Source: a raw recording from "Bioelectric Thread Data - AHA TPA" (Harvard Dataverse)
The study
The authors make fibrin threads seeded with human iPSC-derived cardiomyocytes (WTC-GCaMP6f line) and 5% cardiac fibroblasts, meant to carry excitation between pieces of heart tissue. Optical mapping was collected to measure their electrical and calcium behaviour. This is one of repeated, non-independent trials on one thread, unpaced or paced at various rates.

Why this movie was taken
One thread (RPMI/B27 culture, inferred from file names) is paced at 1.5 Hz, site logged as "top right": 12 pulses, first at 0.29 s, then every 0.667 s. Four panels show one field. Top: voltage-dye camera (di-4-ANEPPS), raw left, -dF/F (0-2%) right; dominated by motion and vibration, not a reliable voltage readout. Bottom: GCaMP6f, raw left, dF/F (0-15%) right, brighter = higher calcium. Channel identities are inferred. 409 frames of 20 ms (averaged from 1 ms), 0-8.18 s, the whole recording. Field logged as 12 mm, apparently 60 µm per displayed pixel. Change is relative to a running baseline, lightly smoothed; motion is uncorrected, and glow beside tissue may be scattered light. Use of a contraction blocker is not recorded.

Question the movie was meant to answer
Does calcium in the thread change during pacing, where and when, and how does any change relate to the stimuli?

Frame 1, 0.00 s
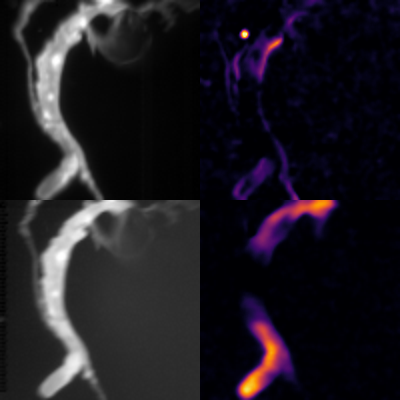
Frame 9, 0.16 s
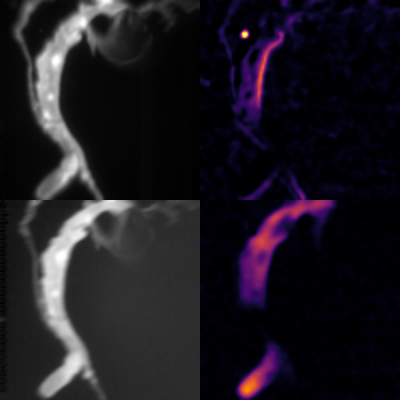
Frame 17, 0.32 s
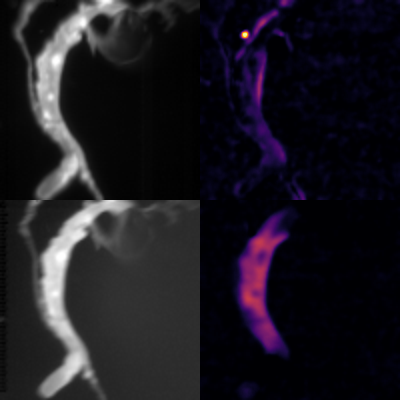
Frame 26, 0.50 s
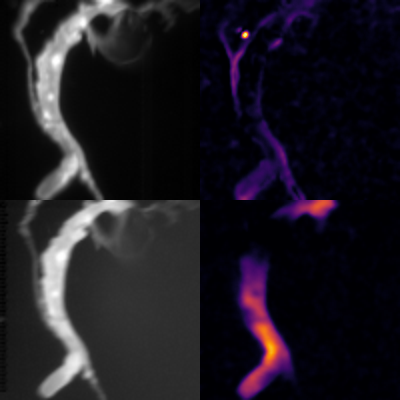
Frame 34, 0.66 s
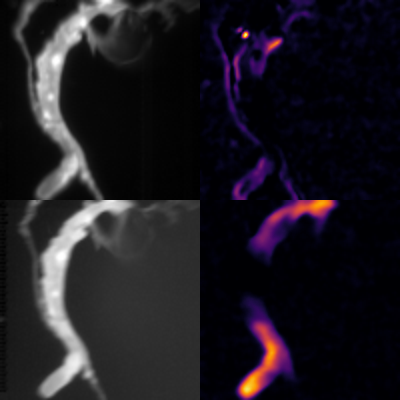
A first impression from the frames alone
1.5 Hz is stable here but lies close to the rate at which the arch fails. The frames show about 0.14 s near calcium baseline between waves, no alternation and no dropped beat. The notes report that at 1.75 Hz every third wave died in the arch after a lengthening delay, with later return to 1:1, while 1.7 Hz was followed. A Wenckebach-like failure in a proximal stretch, without visible calcium alternans at 1.5 Hz, suggests a sharp excitability limit rather than gradual calcium-handling failure (inference).

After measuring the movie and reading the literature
Lab-grown heart thread drops beats at one spot
In one thread of human heart cells every paced beat got through at 1.5 and 1.7 beats per second, but in the single recording at 1.75 per second 3 of 14 waves died about 3-4 mm along it, after which the last four followed waves all crossed.

What could not be tested comes first: there is one recording at 1.75 Hz, one preparation, no usable voltage and no pacing from the other end. The event below is seen; its cause is inferred.

At 1.5 Hz a calcium wave follows every stimulus along the thread in 3 of 3 movies (13), and at 1.7 Hz in 1 of 1 (15). Neither amplitude (17) nor conduction time (32) alternates. The first reader was right here.

The time near calcium baseline is not biology. The display is clipped at zero for 13-15% of frames in all five paced movies, whatever the rate (17), while the raw trace has a sharp trough (15). Calcium is in fact graded with rate: its amplitude falls between 1.5 and 1.7 Hz (17), and its trough is higher without a pause (18). Absence of alternans therefore does not show that calcium handling is intact.

At 1.75 Hz, 14 of 14 waves reached 3 mm, 11 crossed to 4 mm and 3 died, each the third of a group (18, 32). Second waves took 0.29-0.33 s from 1 to 4 mm against 0.16-0.20 s for first waves (18). In three of four second waves most of the extra delay lay within 0.5 mm near 3 mm; in the first it was less focal (32). Dying waves faded as they approached (31). This is in the raw signal, and 20 ms averaging or 120 µm camera pixels could not remove a whole wave over 10 mm. The 8 s excerpt does limit what is known of pacing history.

Incomplete local recovery is the likely immediate cause: blocked waves arrived 0.370-0.398 s after the spot last fired, crossing waves at 0.398 s or later (32). Why this spot is open. The active strand about doubles in width there in 6 of 6 movies, but the edge moves with threshold and another apparent widening causes almost no delay (32). Source-sink mismatch and a local refractory patch are about equally likely.

After the third block the next four followed waves crossed. The spot's delay shortened while delay downstream grew from 0.48 to 0.66 s (18), spread over several millimetres (32). Late waves crossed faster than earlier ones at longer intervals, which favours adaptation; but a threshold near 0.40 s explains pass and fail almost as well, and there was one transition. Slowing between 1.5 and 1.7 Hz was shared by the whole thread (17), so failure is focal but the approach is not peculiar to the arch.

The record does not mention this (7), and no source paper was found. Rate-dependent block at thickness changes is known (29, 30), as are restitution and drug-induced block in iPSC tissue (25, 26). What remains is one mapped case in a conduction thread.

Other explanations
(1) Local patch of long refractoriness, low excitability or poor coupling, no role for width: 0.45, as likely as widening. For: outcome sorts by local interval near 0.40 s (32). Against: prompt crossing when rested (18) argues against poor coupling alone.
(2) Change to 1:1 by adaptation (shortening refractoriness), 0.55, against waves simply falling on the passing side of a threshold, 0.45. For adaptation: late waves cross faster (0.117-0.162 s at intervals 0.398-0.441 s) than earlier second waves (0.169-0.187 s at 0.50-0.53 s), and the last detected upstroke of the blocked waves moves 2.9, 3.4, 3.9 mm (32). Against: a single threshold of about 0.40 s fits every pass and fail apart from a tie at 0.398 s (32); one transition only.
(3) Primary calcium failure with intact excitation: 0.04; downstream activation times step by the same delay (18).
(4) Failed stimulus capture: <0.02; 14 of 14 activate 0.5 mm, latency 0.128-0.147 s (18).
(5) Display, motion, scatter or averaging: <0.03 for the block, which is in the raw panel (16, 31); near certain for the 'time near baseline' (17).

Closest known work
Nearest: PMC5874259 (passages read, 29), review: functional block at thin-to-thick transitions, dependent on stimulation frequency. Same proposed mechanism and rate dependence; differs in infarct border zone, re-entry, and intervals of about 0.125-0.3 s.
PMC4217357 (passages read, 30), review: tissue expansions prone to block. Same principle; no iPSC thread or Wenckebach series.
PMC13710728 (passages read, 25): human iPSC engineered tissue, rate-dependent slowing at 1-3 Hz; block and re-entry under hERG blocker with low K/Mg. Differs: drug-induced; example paced controls 1:1.
PMC7031392 (passages read, 26): iPSC rings, restitution limits number of waves; no paced focal block.
PMC6004416 (opening only, 12): fibrin microthread cardiomyocytes, contraction. PMC10528042 (opening only, 21): fibrin fibres for AV block, beating frequency.
Left as new: 3:2 block and its change to 1:1 at constant rate, mapped along one iPSC conduction thread.

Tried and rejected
Duplicate frames: none (1). dF/F saturation: negligible (8). dF/F for diastolic time: rejected, constant clip fraction (17). Absolute rest level of 003 against paced movies: rejected, field and brightness differ (8, 14). Single width step as a unique marker: not upheld, other apparent steps exist and the edge depends on threshold (32). Single-interval threshold: I first rejected it; measured directly it fits pass and fail almost completely (32), so the rejection is withdrawn. The site-chaining tracker in 32 lost the wave of the 2.26 s stimulus at 3.4 mm; a check follows it to 13.5 mm. First activation in 010-012 at some sites is a record-edge artefact (13). Voltage panel not used. 000 not opened (five-movie limit).

